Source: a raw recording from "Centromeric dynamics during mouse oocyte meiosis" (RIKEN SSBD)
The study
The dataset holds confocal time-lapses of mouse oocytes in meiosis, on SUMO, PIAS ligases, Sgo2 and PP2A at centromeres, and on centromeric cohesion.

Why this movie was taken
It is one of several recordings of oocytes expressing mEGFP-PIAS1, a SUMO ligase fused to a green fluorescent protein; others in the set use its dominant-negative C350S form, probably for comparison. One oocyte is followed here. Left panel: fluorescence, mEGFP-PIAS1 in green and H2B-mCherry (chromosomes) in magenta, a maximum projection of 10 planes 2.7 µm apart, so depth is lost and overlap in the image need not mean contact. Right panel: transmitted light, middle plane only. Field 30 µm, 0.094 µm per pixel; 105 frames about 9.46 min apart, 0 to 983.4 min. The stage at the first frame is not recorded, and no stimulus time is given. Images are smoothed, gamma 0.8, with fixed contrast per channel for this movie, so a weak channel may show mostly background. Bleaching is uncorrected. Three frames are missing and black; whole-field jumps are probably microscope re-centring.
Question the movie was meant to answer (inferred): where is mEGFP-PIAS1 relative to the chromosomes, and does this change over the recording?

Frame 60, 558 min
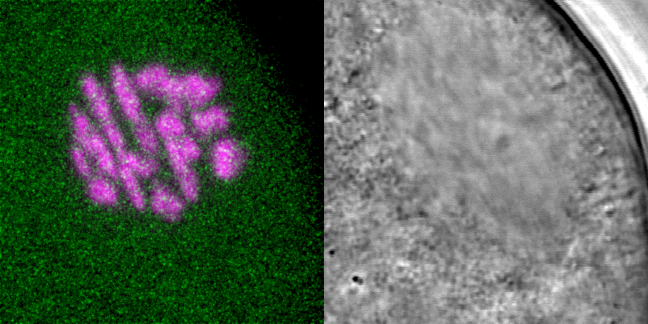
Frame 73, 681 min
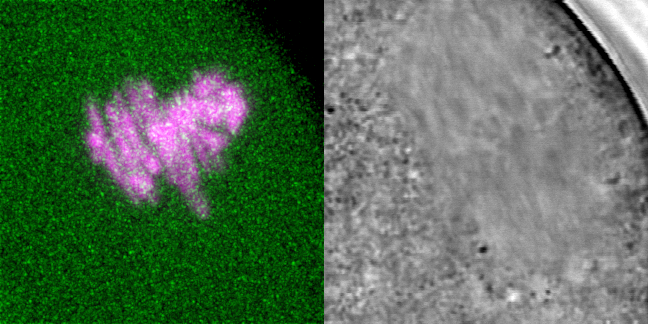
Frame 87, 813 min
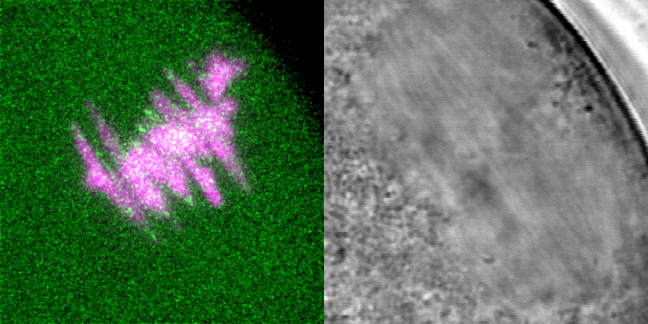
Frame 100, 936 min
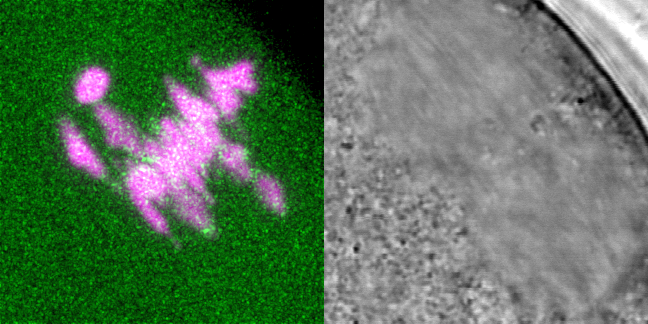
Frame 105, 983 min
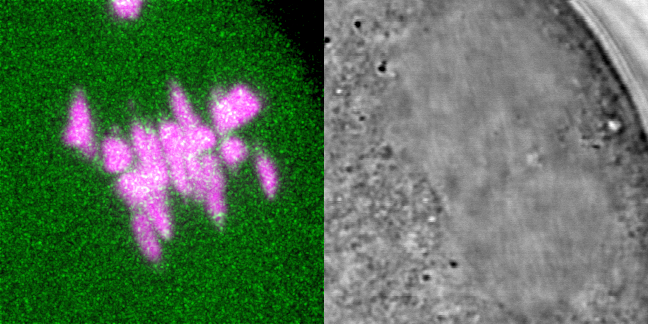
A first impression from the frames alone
Small mEGFP-PIAS1 foci and short strands lie partly outside the H2B-labelled chromatin. Seen: on top of the uniform coat, foci and strands recur at 756-870 and 936 min. Some sit at tapered tips, but a cluster beside one plate face at 785 min, a compact focus between bivalents at 870 min and a patch near an inner end at 936 min carry little H2B. Known: mouse chromosomes are telocentric, so tips are expected centromere sites; a PIAS ligase joins a SUMO-rich ring complex between homologues in C. elegans oocytes. Inference: these could be kinetochore or centromere pools, DNA-poor SUMO assemblies, or protein on stretched chromatin threads too thin for H2B to show. Aggregates of overexpressed fusion and depth merging are real alternatives.

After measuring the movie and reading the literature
SUMO-ligase specks beside chromosomes in stalled mouse oocytes
In two of three mouse egg cells that made tagged PIAS1, a SUMO ligase, and stayed undivided for about 16 hours, the protein late on formed small specks and strands at chromosome edges and in gaps where the chromosome marker is weak; what they are was not tested.

Untested first: there was no centromere marker, unprojected stack, mEGFP-only oocyte or dominant-negative oocyte held equally long in metaphase I, and I did not run the focus detector on the H2B channel. Cause and identity of the foci are therefore open.

In the main oocyte mEGFP-PIAS1 slowly builds a coat on the bivalents. H2B-poor foci beside the chromosomes are no denser than cytoplasmic noise until frame 79, then reach 4.3 times noise in frames 80-102, while the coat hardly changes. Channel offset is below a pixel. The residual pattern recurs weakly in the next frame and is lost by four frames. The three foci named by the first reader were not followed singly.

H2B-poor foci occur in metaphase I in 2 of 4 wild-type oocytes: the main one and L7, where patches are much clearer, lying at bivalent ends and in gaps. L14 stayed in metaphase I with a similar coat and no such excess. L17 had none before division and many after anaphase I. Neither of two dominant-negative oocytes shows them convincingly, though L24 has a slight excess (1.5x, p=0.014); both divide before the wild-type onset time, so ligase activity, expression and time in metaphase I are confounded.

The likeliest reading, about even odds, is PIAS1 at centromeric or pericentromeric ends that are drawn thin during a long metaphase I. In L7 seen from the side, strands point outward from both plate faces, and foci favour edges facing along the short plate axis (p=0.0025). Against it, the bias in the main movie is small and was present before onset, it is reversed in L7's tilted view, and axial position is not poleward in L7 or L14. L14's residual persists as well without H2B-poor foci.

Could processing produce it? Maximum projection of planes 2.7 µm apart inflates noise, merges depths and can make a focus seem to fill a gap; the cytoplasmic and earlier-frame controls make it unlikely that noise explains the population. Projection could create apparent bridges, and coat on dim tapered tips could add to the rim count. Bridging of non-homologous bivalents is seen only by eye in one oocyte.

The probable source, Ding et al. 2018, could not be read; a citing paper says it places SUMO and PIAS in cohesin maintenance after anaphase I. The nearest paper opened is PMC5222697, where a worm PIAS protein forms a midbivalent ring, a different place. Centromeric PIASγ activity in mitosis and pericentromeric SUMO in oocytes make this a new case of a known kind. Searches returned no report of late H2B-poor PIAS1 foci in metaphase I.

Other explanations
(1) DNA-poor SUMO/PIAS assemblies or overexpression aggregates seeded on chromosomes, about 0.25. For: late growth; some L7 foci clear of H2B by eye. Against: cytoplasmic foci do not rise. L17's large green blobs (frames 95-103) lie in a polar body that looks degenerate and may be a different object. Untested: mEGFP-only control.
(2) Ordinary coat on thin, dim tips, plus depth merging, with no separate pool, about 0.15. For: median H2B at foci is 0.37, not zero; most green lies within the low H2B contour in L10. Against: L7's patches are brighter than the coat and sit in gaps; L14 has the coat without the excess. Untested: H2B-channel detector.
(3) PIAS1 on strands linking neighbouring bivalents, about 0.07. For: L7 frames 76-83 by eye. Against: contact cannot be seen; residual correlation falls from 0.176 to 0.085 to 0.016 at one, two and four frames, though rotation of the set also lowers it.
(4) Midbivalent ring as in C. elegans, <0.03: no ring seen, foci at ends and outer gaps.
(5) Noise, bleed-through or misregistration of channels for the whole population, about 0.02: no coat at strong H2B early (0.04-0.06, frames 11-30), offset below 1 px, no earlier excess. Single L10 specks can still be noise.

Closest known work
Nearest opened: PMC5222697 (passages), C. elegans oocytes, PIAS orthologue GEI-17 and SUMO in a midbivalent ring, then the spindle midzone. Same: PIAS-family protein locally concentrated on meiosis I bivalents. Differs: mouse, ends and outer gaps, late, overexpressed. 
Others opened (passages): PMC12436617, cites Ding 2018 for SUMO/PIAS and pericentromeric cohesin after anaphase I; no metaphase I foci in the passages. PMC1762334, human PIASγ directs topoisomerase II to centromeres, and Xenopus PIASγ has centromeric substrates; other paralogue, mitosis. PMC9194678, SUMO at peri-centromeric heterochromatin in prophase mouse oocytes and around chromosomes after resumption; no PIAS1 foci in the passages. PMC11496499, SUMO-2/3 with Aurora B in mouse oocytes. 
Abstracts only, not opened: PMC3338505 (PICH/BLM centromere bridges), PMC4207608 (heterochromatic threads, Drosophila oocytes). 
Left as new, if anything: late, H2B-poor PIAS1 foci and strands in 2 of 4 oocytes in metaphase I.

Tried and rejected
A check (first persistence script) returned nothing; replaced by a check. The finer detector (z>5) agreed for L10 (edge 0.308 vs cytoplasm 0.051, frames 81-90) and L7 but is more prone to speckle. The H2B-poor criterion finds no excess in L7 frames 70-83 (0.9x, p=0.64), against what is plain by eye; blurred H2B in narrow gaps may raise the cutoff, but this was not checked. All foci there reach 42.3 per frame vs 7.7 in frames 40-69. Small pre-onset persistence also exists in L7 (0.015±0.006) and L14 (0.013±0.007), so the residual may keep some chromosome shape. Absolute intensities were not compared between movies (contrast set per movie). L19 and L27 (dn) were not opened (limit of five). L17 lacks 29 frames, and its egg chromosomes partly leave the field.

